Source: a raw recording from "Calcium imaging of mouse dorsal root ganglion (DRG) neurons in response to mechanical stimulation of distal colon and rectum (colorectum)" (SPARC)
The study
The authors remove mouse colorectum with its spinal nerves and DRGs (T12 to S1), keep them connected in warm Krebs solution, and record sensory neurons while stimulating the colorectum mechanically, then chemically, to characterise colorectal afferents and locate them among the ganglia.

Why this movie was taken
It is one of many recordings made to find responding neurons ganglion by ganglion. It shows a T13 ganglion from mouse 20200827 (zymosan group; sex and age not given). VGLUT2 sensory neurons express the calcium sensor GCaMP6f (brighter when calcium rises); few of a ganglion's neurons serve the colon. The stimulus, read from the file name, is probably graded colorectal distension (15 to 60 mmHg); onset times are not recorded. Left: widefield fluorescence, reduced in size. Right: the same field, aligned, showing each spot's rise over baseline relative to its surroundings (black none, white 8%), lightly smoothed in space and time. The right panel hides changes shared by the whole field; movement, focus shifts or debris can light it up, and rings or crescents during shifts are probably dust. 175 frames, one kept in 7 of 1225, so brief events can be missed. No time stamps (complete recordings of this series last about 30 to 35 s); scale unknown.

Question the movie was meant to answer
Do any neurons in this ganglion change their calcium signal during colorectal stimulation, and if so, which, when and for how long?

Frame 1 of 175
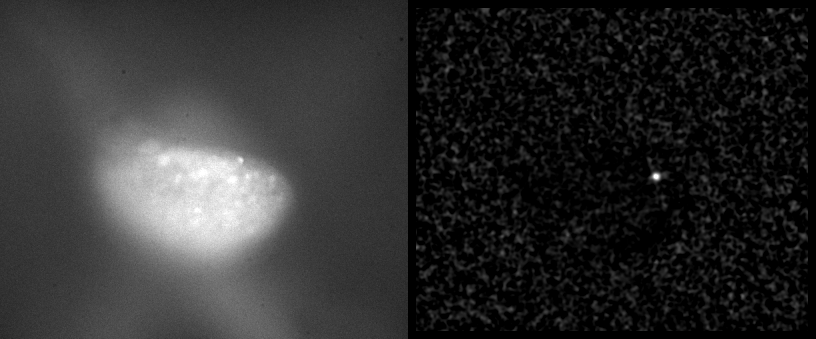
The T13 ganglion is a capsule packed with sensory cell bodies, here the bright oval, and the dim bands leaving it are probably its nerve and root. Each neuron is pseudounipolar: one axon branch reaches a peripheral target and the other enters the spinal cord. When a colonic ending is stretched, mechanically gated channels depolarise it, spikes travel along the axon, and those that invade the soma open voltage-gated calcium channels. Calcium then binds GCaMP6f, so the VGLUT2 neuron brightens quickly and fades over a second or so after firing stops. Distension probably tests which few cells here serve the colon; zymosan, known from other work to sensitise colorectal afferents, may have altered their thresholds.

At the start, nearly all the ganglion is quiet relative to its baseline. Resting GCaMP fluorescence picks out some somata above a diffuse glow from out-of-focus cells, but that brightness reflects expression and depth as well as calcium. One compact spot near the ganglion's tapered end is already well above baseline and coincides with a small bright body, probably a neuron whose calcium is raised. With no onset time known, this could be ongoing firing or an early response; a single frame cannot exclude a slight shift of a bright particle.

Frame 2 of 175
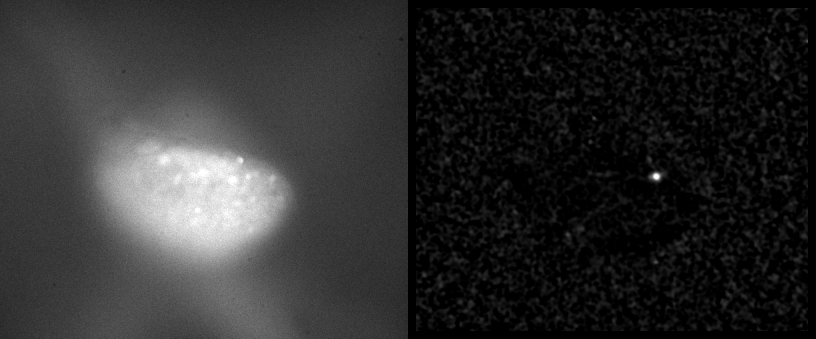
The same single neuron probably still has raised calcium, and no other cell has clearly joined it. Its signal stays about as strong and as compact, fixed on the small body near the tapered end, while the other visible somata stay within the flicker of the background.

If this recording lasts about as long as others in the series, only about 0.2 s has passed. GCaMP6f takes longer than that to fade in a soma, because calcium must first be pumped out or taken into stores and then leave the sensor. A steady signal therefore fits either continued firing or the tail of a burst that has just ended, and the temporal smoothing also makes neighbouring frames look alike. The lack of any spread to neighbours fits activity confined to one afferent, but does not show that the colon drove it. A fall back to baseline later would favour a calcium transient over a displaced particle.

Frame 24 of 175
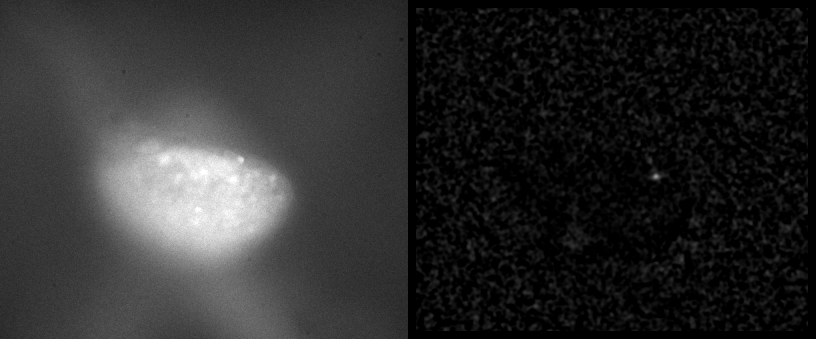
The one active neuron is losing its raised calcium, probably because its firing is dwindling or has stopped and pumps, stores and mitochondria are clearing the load. Its signal holds for about a third of the interval, then falls steadily to roughly 40% of its starting level, and the small body near the tapered end also dims in the raw fluorescence. It fades in place, which favours a calcium transient over a displaced particle, though slow defocus or local bleaching could contribute.

The ganglion shifts by a small fraction of this soma's width as the fall begins, and stays shifted. A second recording of this ganglion, and one named for distension from another mouse, shift at the same moment, so this is probably the first and lowest pressure step pulling on the nerve. The neuron's calcium was already high before it and fell during it. Spontaneous activity, or the tail of an earlier stimulus, therefore fits better than a response to this step.

The fall so far takes about 3 s on the usual timing. GCaMP6f in these somata can resolve single spikes at up to 4 Hz in other work (PMC6513768), so tapering firing or slow clearance of a large load is likely. No other soma clearly responds: a diffuse patch deeper in the ganglion barely exceeds background flicker.

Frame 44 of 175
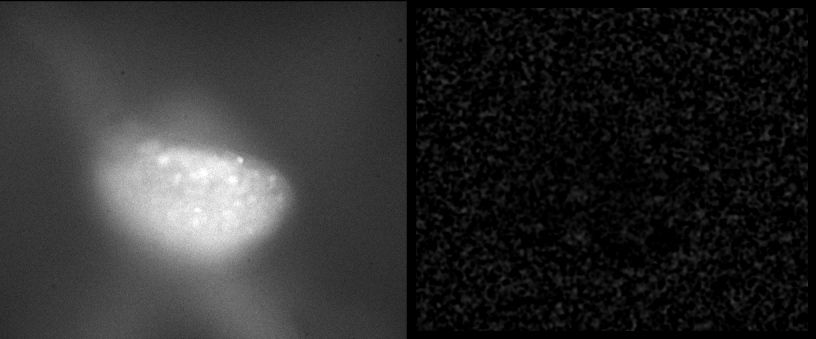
The active neuron all but finishes its recovery and the ganglion falls quiet. Its calcium signal holds briefly at a bit over a third of its starting level, then shrinks in place until about a fifth is left halfway through the interval. A faint trace lasts until it merges with background flicker at the very end. The return towards baseline strengthens the reading of a calcium transient, although slow defocus is still possible.

On the usual timing the whole decline takes 6 to 7 s and is close to a single exponential with a time constant of about 3 s. In other work on DRG neurons, pumps on the plasma membrane and endoplasmic reticulum do most of the clearing, with mitochondria adding to recovery after large loads (PMC6709205). Sparse continuing spikes could also stretch the tail, and these frames cannot separate these causes.

The ganglion moves back about 40% of the way through and shifts again, slightly further, about 1.5 s later. If these shifts mark distension, the first pressure step has ended and a second has begun. Neither the end of the first nor the opening second of the next recruits a clear afferent here. The diffuse patch deeper in the ganglion persists almost unchanged and remains too weak to count as a response.

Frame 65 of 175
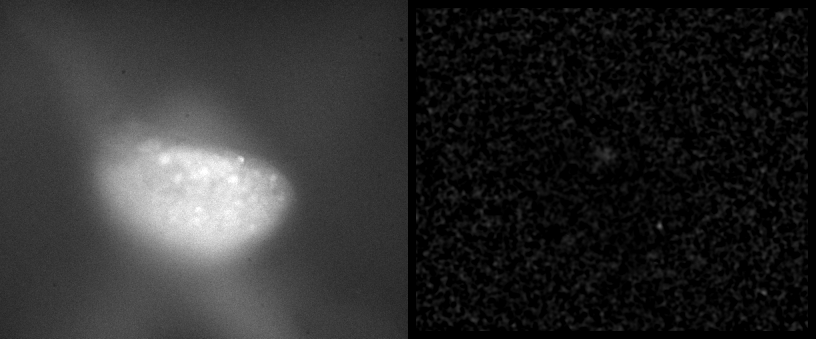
The ganglion stays quiet through about two thirds of this interval, then one small source begins to gain calcium. A compact point near the ganglion's margin, in its tapered half, emerges faintly, stays in place and strengthens over the last 1.2 to 1.4 s on the usual timing. That is slow for GCaMP6f after a single brief burst, but would fit spikes adding calcium faster than pumps remove it.

The ganglion stays shifted from the start almost to the end of the interval, as if one pressure step is being held. The point appears 3 s or more after that step began, so it cannot be a movement artefact of the onset. It could be an afferent recruited late in a sustained stretch, but a spontaneous start is equally possible.

That reading is tentative. The point looks smaller than most visible somata and has no obvious bright body beneath it. It lies well away from the earlier neuron, near the opposite margin, so if neuronal it is a different cell.

A broader, weak glow grows near the other margin at about the same time, while the ganglion is not moving. It is two to three times as wide as the small source, so it could be an out-of-focus neuron gaining calcium too; a shared onset would suit a common stimulus, but a local focus change cannot be excluded.

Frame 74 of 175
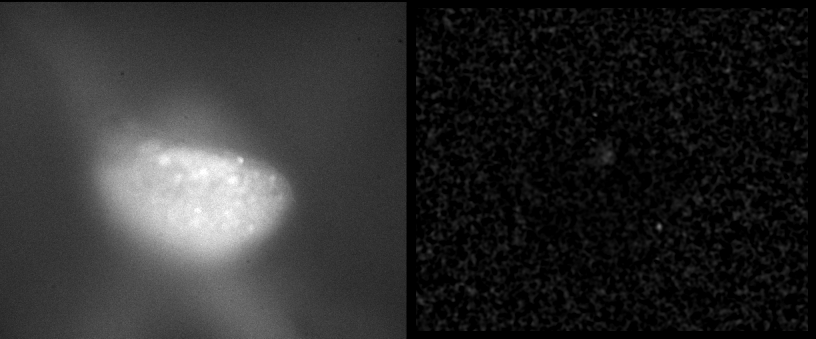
The small source in the tapered half is probably a neuron that keeps its calcium modestly raised. Its signal strengthens over the first third of the interval. The processed signal then dips, but the raw fluorescence stays level at about 3% over baseline, so a true fall is doubtful. On the usual timing this takes under 2 s. A neuron that fired only one short burst should have begun to clear, so some spiking, or slow clearance, probably keeps its calcium up.

A small, faint body now appears to lie beneath this point. The speck outside the ganglion has vanished while this source persists in place, which weakens the case for drifting debris.

The ganglion moves back at the start and shifts out again near the end, further than before, as if one pressure step has been released and a stronger one has begun about 1.5 s later. The first strengthening follows the return, so movement could add to it, yet the source was already rising beforehand. The neuron's calcium does not clearly fall during this gap, so it does not simply follow the pressure.

The broad glow near the opposite margin strengthens slightly and stays weak. Because it began before the ganglion moved, an out-of-focus neuron is now the better explanation, though not a secure one.

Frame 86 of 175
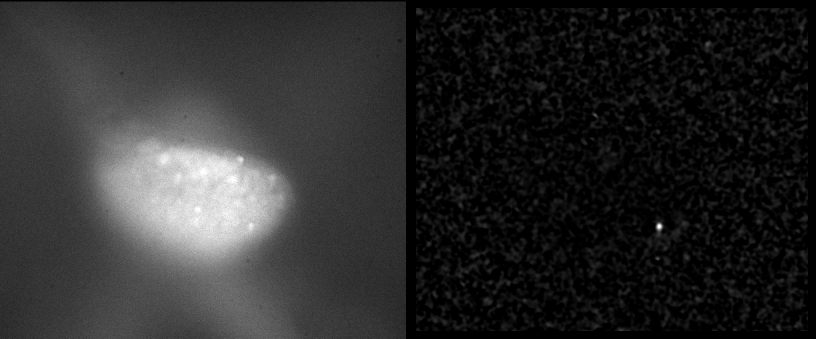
The small neuron near the margin of the tapered half gains more calcium, so it is probably still firing. Its GCaMP6f signal climbs over the first third of the interval, holds with a slight dip that is within the noise of the raw fluorescence, then rises to its strongest level yet at the end. Its soma now stands out more clearly in the raw fluorescence. Over 2 s or so on the usual timing, its calcium should have fallen had spiking stopped, so new spikes must be reopening calcium channels before pumps empty the soma.

The ganglion stays shifted throughout, further than in the earlier holds, as if a third and stronger pressure step has just begun. A renewed climb at this point is what a distension-sensitive afferent would do. The steepest rise comes more than 2 s into the hold, though, so irregular spontaneous firing could look similar.

The speck outside the ganglion recurs faintly, probably as dust, but does not follow the neuron's gain.

The broad glow near the opposite margin fades almost to flicker while this neuron strengthens. If it is a deep neuron, its response was brief and did not last into this step. No other soma is clearly recruited.

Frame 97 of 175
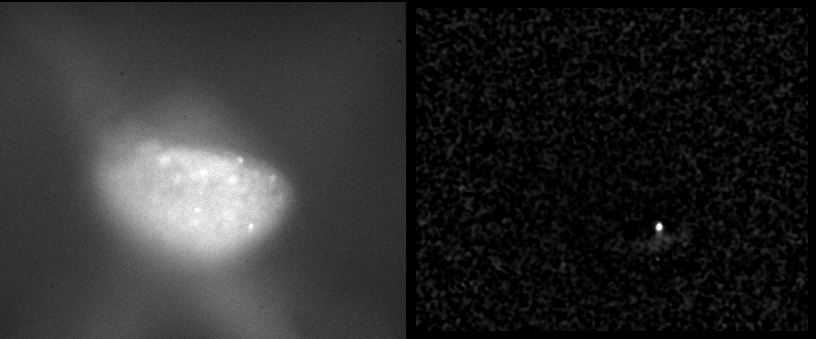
The neuron near the margin of the tapered half adds more calcium, so it is most likely still firing. Its raw fluorescence climbs through most of the interval, from about 5% to 8% above baseline, and its soma stands out more sharply; the processed signal only seems to level off because the display clips at 8%. On the usual timing this cell's calcium has now been raised for 7 to 8 s, too long for one brief burst.

The ganglion stays shifted until the last moment, when it starts to move back, so the climb falls within what is probably a single held pressure step of 4 to 5 s. Sustained spiking with calcium entry outpacing pumping would fit a slowly adapting afferent during that hold. The timing is suggestive rather than decisive, because spontaneous firing could coincide with it.

A weak, diffuse glow develops just outward of the soma and persists, changing shape. It could come from out-of-focus neurons or scattered light, but it spreads along the ganglion's edge, so slight tissue movement is at least as likely. No second discrete soma is recruited.

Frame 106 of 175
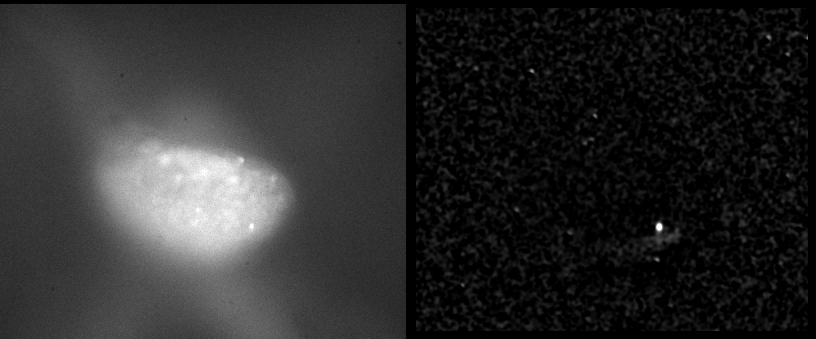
The neuron near the margin of the tapered half holds its calcium high for the whole interval, so its spiking has probably not stopped. Its raw fluorescence stays at about 8% over baseline, with no fall beyond noise. On the usual timing this brings the raised period to 8 to 10 s.

The ganglion moves most of the way back early in the interval and stays there for about 1.5 s, as if the third pressure step had been released. The neuron's calcium does not drop in that gap. Either it keeps firing after the stretch eases, or it clears too slowly for so short a rest to show; an afferent that stopped at once and cleared fast is excluded. A cell firing spontaneously would also ignore the gap.

The ganglion then shifts abruptly at the end, by more than in any earlier step, probably as the strongest distension begins. Small specks appear across the field, many outside the ganglion, so they are dust displaced relative to the tissue rather than recruited cells. The glow outward of the soma returns as a band along the ganglion's edge, which strengthens the case for movement over out-of-focus neurons. The active soma was bright well before this shift, so its signal does not depend on it.

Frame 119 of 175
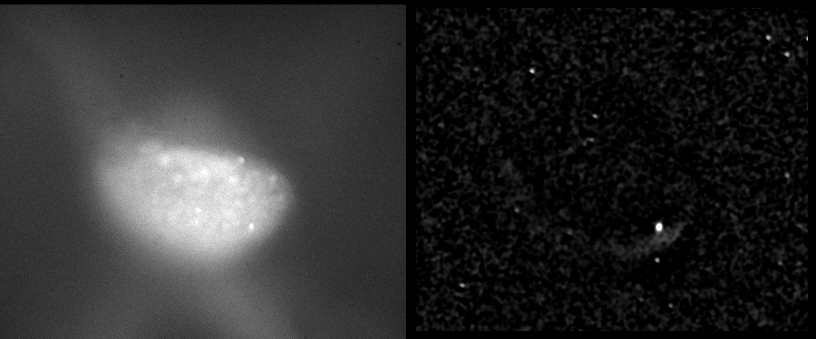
The neuron near the margin of the tapered half still has raised calcium, so it is probably still firing. Its raw fluorescence stays at about 8% over baseline, with no sign of decay and no clear further gain. On the usual timing this adds a little over 2 s, bringing the raised period to 10 to 12 s. A burst that ended early should have begun to clear by now, so continued spiking, perhaps with slow mitochondrial release, remains the better explanation.

The ganglion is held at its largest displacement, roughly the width of this soma, probably under the highest pressure of the series. The neuron adds little calcium on top of its previous level. Its firing may already be near its ceiling, its sensor or calcium entry may be limiting, or the cell may not be following distension at all.

The specks outside the ganglion persist in fixed places, as expected of dust during a sustained shift. The weak band along the edge lengthens into an arc, and a faint patch develops toward the blunt end. Margin-following glow fits tissue movement or tilt better than recruited afferents, and movement may add slightly to the neuron's signal. No second soma clearly responds, even at this step.

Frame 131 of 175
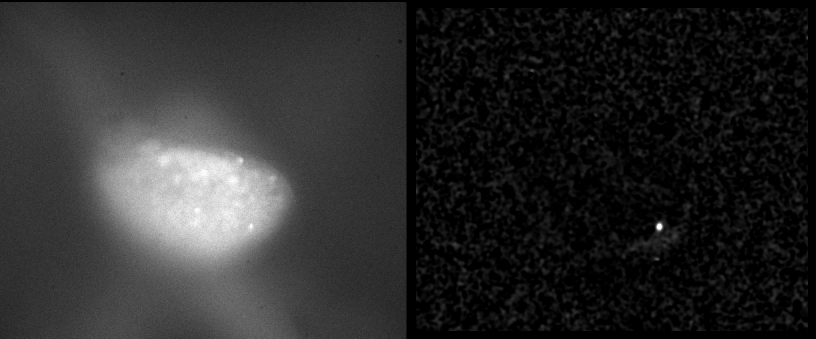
The neuron near the margin of the tapered half still holds its calcium high, so it is probably still firing, perhaps less strongly by the end. Its GCaMP6f signal stays compact and strong at about 8% over baseline until the ganglion moves back, then slips to about 7%. The soma also looks a little duller in the raw fluorescence, which could be early clearance or just the loss of a small movement contribution. On the usual timing the raised period now reaches 12 to 15 s.

The ganglion stays fully displaced for most of the interval and springs most of the way back at the end, probably because the strongest distension is released after 4 to 5 s. The specks outside it weaken abruptly together and are almost gone, and the marginal arc and the patch toward the blunt end recede too. Those signals therefore came from movement rather than recruited afferents, whereas the neuron's signal outlasts them.

A second recording of this ganglion shifts by almost the same amounts at the same moments but shows no bright soma at this place, probably because it was focused at another depth. The shift alone therefore does not create such a signal. No second soma responds here.

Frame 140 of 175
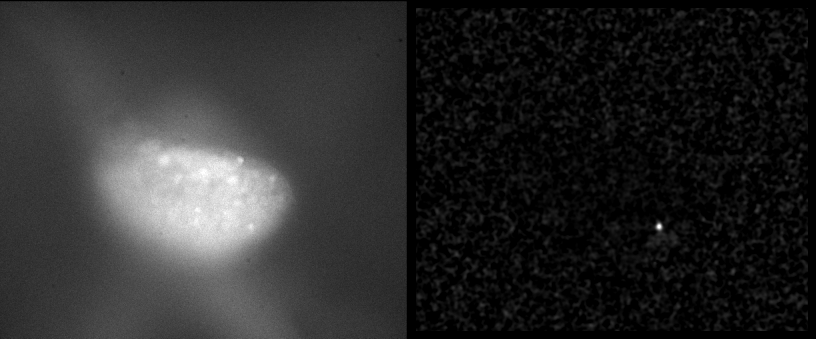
The neuron near the margin of the tapered half has begun to lose calcium, as its firing slows or stops and pumps and mitochondria start to win over entry. Its GCaMP6f signal stays strong but shrinks gradually over the interval, to about three quarters of its plateau in the raw fluorescence, and its soma is less distinct by the end. On the usual timing this takes nearly 2 s and brings the raised period to 14 to 16 s.

The fall begins about when the ganglion moves back, so it probably follows release of the strongest distension. That timing favours a distension-linked afferent, though one coincidence cannot prove it. The first part of the decline is slow, which fits tapering spikes or delayed mitochondrial release better than an abrupt stop.

The ganglion has nearly finished settling: the marginal arc contracts and the streak outside the ganglion disappears, so a small focus contribution to the neuron's dimming remains possible. A weak patch just outward of the soma outlasts both, so movement may not explain all of that glow; scattered light or a deep neuron could add to it. No second discrete soma responds.

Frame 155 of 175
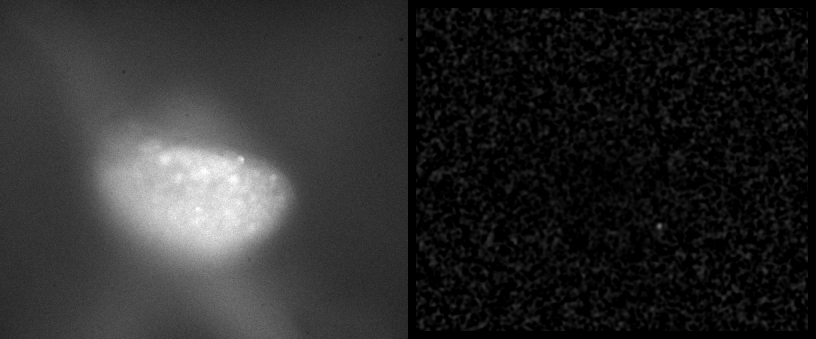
The neuron near the margin of the tapered half is now clearly clearing its calcium, so its firing has probably stopped or become sparse. Its GCaMP6f signal fades in place along a smooth curve. It is still at about half its plateau midway through the interval and falls to about a quarter by the end, while its soma sinks into the surrounding glow in the raw fluorescence. Neighbouring somata stay distinct, which argues against a general loss of focus. On the usual timing this takes nearly 3 s, and calcium has been raised for 17 to 19 s.

Half the signal has gone about 3 s after the ganglion sprang back from its largest shift. A steady decline with no fast first phase suggests that spiking tapered off, or that pumps, stores and mitochondria cleared a large load slowly. The earlier gap of about 1.5 s between steps was therefore too short to empty this soma, which may be why its calcium did not dip there. An afferent released from distension would behave this way, but a spontaneous bout ending could too.

The patch outward of the soma disappears early, while the neuron is still bright, so it gives little support for a deep second neuron. No other cell is recruited.

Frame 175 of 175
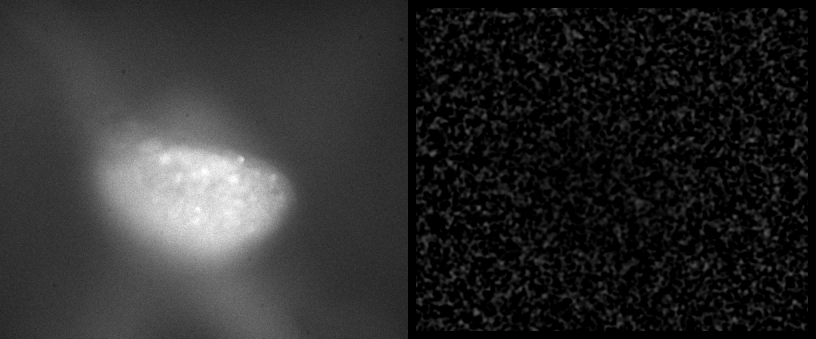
The neuron near the margin of the tapered half finishes clearing its calcium, and no compact soma is active at the end. Its weak remnant fades in place, is only a trace by about a third of the way through, and merges with flicker in about the last quarter. Neighbouring somata stay distinct, so pumps and mitochondria have probably removed the load after firing stopped. On the usual timing, calcium was raised for about 19 to 22 s.

A faint, broad patch deeper in the tapered half brightens from about midway and stays up to the end, although the last frame's noise partly hides it. It begins long after the large ganglion shift, so it could be a deep neuron starting spontaneously, but slow tissue or focus drift is as likely and it is too weak to count as a recruited cell. The final rise in speckle covers the whole field and probably reflects less temporal smoothing at the recording's end.

Overall, the ganglion shows one early decaying transient and one long calcium rise, with no broad recruitment. The ganglion's own shifts suggest four growing pressure steps. The first cell was active before them. The second rose during the second and third and recovered after the fourth, so it is a plausible distension-sensitive afferent, but one run cannot prove it or its colonic identity.

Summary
The T13 ganglion houses sensory cell bodies whose axons link peripheral tissue to spinal cord. Spikes reaching a VGLUT2 soma admit calcium, which GCaMP6f reports; pumps, stores and mitochondria then clear it. Times assume a 30 to 35 s recording.

Two neurons probably became active, one after the other. The first, near the tapered end, already had raised calcium at frame 1, began to fall at about frame 9 and merged with background near frame 44 (7.5 to 9 s). The second, near the opposite margin of the tapered half, began to rise at about frame 58 (10 to 12 s). It climbed to about 3%, held, climbed again to about 8% by frame 97, and stayed there to about frame 129 (22 to 26 s). It was half cleared near frame 147 and back in flicker by about frame 170 (29 to 34 s).

The ganglion itself shifted four times, each time further: frames 8 to 31, 40 to 64, 73 to 97 and 105 to 129. Each hold lasted 4 to 5 s, with gaps of about 1.5 s. The same schedule appears in a second recording of this ganglion and in a recording named for distension from another mouse, but not in a shear-flow recording. Earlier work with this preparation stepped pressure through 15, 30, 45 and 60 mmHg for 5 s each (PMC6513768). The shifts therefore probably mark those steps pulling on the nerve.

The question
Largely answered, if the shifts are the stimulus. The first neuron was active before the first step and cleared during and after it, so distension in this run did not start it; its onset and full duration are unknown. The second is the convincing responder. It was silent through the probable 15 mmHg step, started 3 s or more into the second, rose most in the third, did not fall in the gaps, gained little in the fourth, and cleared after release, with calcium raised for about 19 to 22 s. This would suit a high-threshold afferent that is slow to start and stop. Movement does not explain it: it was absent during the first step, outlasted the last, and is missing from the second recording despite almost the same shifts.

Distension is still not proven as its cause, because pressure was not recorded, its onset does not coincide with a step, and there is no repeat at this depth. A broad, weak glow near the other margin (about frames 56 to 90) may be a third, out-of-focus neuron. Brief or weak responses, or deep cells, may have been missed.

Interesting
1. The second neuron integrated across steps instead of following them. It may fire on after stretch eases, or it may clear calcium too slowly: its fall has a time constant of 2 to 3 s, longer than the gaps. Zymosan, which raises pain responses to distension in other work (PMC6288476), could have prolonged firing. Fairly sure of the timing, unsure of the cause. Record pressure and the axon, lengthen the gaps, repeat the run, and compare saline mice.

2. Both active cells were dim when quiet, whereas the somata bright at rest showed no clear rise. Bright cells may simply express more sensor, or have high resting calcium that limits further brightening. Moderately sure of the contrast, unsure why. Finish with high potassium to test responsiveness, and measure calcium with a ratiometric dye.

3. The active spots are about 4 to 6 pixels wide, against 7 to 13 for the resting-bright somata measured. They could be small-diameter neurons; most colorectal DRG neurons are small or medium (PMC6513768). They could also be partly hidden larger cells. Low confidence, since scale and depth are unknown. Use confocal imaging, retrograde tracing from the colon, and staining for CGRP and neurofilament.

